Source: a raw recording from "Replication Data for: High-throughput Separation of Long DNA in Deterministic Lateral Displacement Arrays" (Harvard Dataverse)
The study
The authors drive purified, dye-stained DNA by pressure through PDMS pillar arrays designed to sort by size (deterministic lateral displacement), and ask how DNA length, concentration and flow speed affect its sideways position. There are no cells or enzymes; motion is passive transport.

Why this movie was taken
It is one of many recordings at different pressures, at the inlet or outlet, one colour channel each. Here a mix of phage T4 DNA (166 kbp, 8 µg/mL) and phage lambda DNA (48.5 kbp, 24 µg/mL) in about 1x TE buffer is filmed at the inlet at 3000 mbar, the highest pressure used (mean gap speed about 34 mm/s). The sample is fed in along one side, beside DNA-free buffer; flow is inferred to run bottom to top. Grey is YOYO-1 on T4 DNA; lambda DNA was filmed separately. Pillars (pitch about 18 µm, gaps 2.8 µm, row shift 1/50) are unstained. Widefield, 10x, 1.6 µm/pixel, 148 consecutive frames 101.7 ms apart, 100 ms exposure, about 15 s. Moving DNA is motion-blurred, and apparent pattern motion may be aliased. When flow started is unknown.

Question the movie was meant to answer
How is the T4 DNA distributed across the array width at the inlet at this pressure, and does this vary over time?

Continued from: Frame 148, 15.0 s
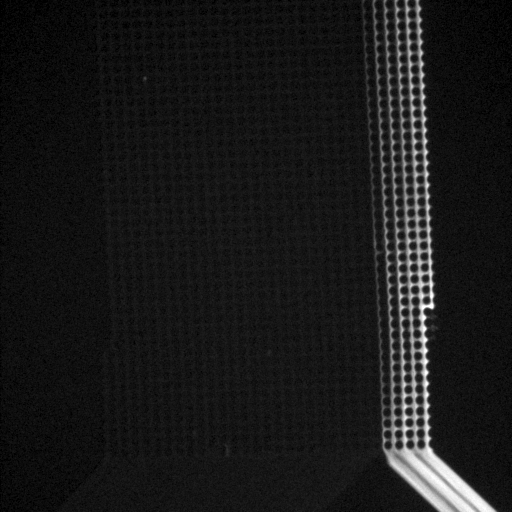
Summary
The system is a passive DNA sorter. Pressure drives YOYO-1-stained T4 DNA, mixed with lambda DNA unseen in this channel, through tilted pillar columns beside DNA-free buffer. At the stated speed, T4 should be stretched at each gap faster than it can recoil, and diffusion is too slow to carry it far sideways. Individual molecules and their shapes are not resolved.

At 0.0 s, T4 already flows in a narrow stream against one wall, with a dim lane bordering the buffer. The stream follows the pillar columns and gains a wall-side lane at the wall step. Its position and width stay the same to 15.0 s, although the DNA in view should be replaced many times each second. Total signal rises by about 5% in the first 4 s. A stretch of signal at a kink in the dim lane drops suddenly at 2.5 and 5.3 s and weakens again from 14.6 s. At 9.7 s the dim lane loses about a fifth of its DNA signal along its whole length, falls to about three-fifths to two-thirds by 12–12.5 s, and only partly recovers. A lane nearer the wall gains about a tenth meanwhile, and the total hardly changes. Within the stream, DNA gathers and clears locally in patches a few rows long. A few objects stay caught in the buffer lanes.

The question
The movie answers this clearly for where T4 lies and partly for how it varies. T4 occupies about 15% of the array width at the entrance and 18% at the far end of the field, all beside one wall. Full inner lanes give way to one dim outer lane, and no T4 is detectable spreading into the buffer. Distribution among the lanes is steady until 9.7 s, apart from short local fluctuations; then the fringe weakens and DNA shifts slightly toward the wall. A lambda recording at the same pressure shows no such step in its fringe, so the step is an event of this run, not a fixed effect of pressure. No regular wave is seen. Each exposure lasts about as long as DNA takes to cross the field, or longer, so faster waves could be hidden. One inlet recording also cannot show whether pillars displace T4 relative to the flow.

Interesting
1. The fringe loss at 9.7 s is already present at the corner where the feed meets the first pillars, so it starts at or before the entrance. A small shift in sample–buffer balance or material lodging at the corner could cause it. The change is certain, the cause is not. Logging both inlet flows while filming the feed would test it.

2. A fixed kink in the dim lane, with a brighter stretch fading over about five rows, persists throughout. Its sudden drops while the lane feeding it holds, and a bright object at the same pillar in a lambda recording at 200 mbar where that lane is almost empty, make snagged DNA more likely than a defective gap alone. I lean fairly strongly toward held material, though a defect may be what holds it. Stopping the flow would reveal recoiling tethers, and DNase would remove DNA but leave a defect.

3. The sheltered spaces between pillars vary by about 10–17%, more than the lanes, in patches of about five rows, and at 8.1 s an inner lane brightens only downstream of one pillar. In square arrays of denser DNA, vortices between pillars accumulate and shed DNA (PMC10893274). Similar, weaker behaviour is possible here; brief trapping of tangles is the main alternative. Millisecond imaging at higher magnification, with and without DNA crowding, would separate them.

4. The wall step is too bright to tell whether DNA builds up there. Faint spots just upstream, outside the stream, strengthen by about a fifth near 12 s and then fade, so T4 probably enters and leaves poorly flushed recesses. Switching to DNA-free buffer and timing the washout would test it.

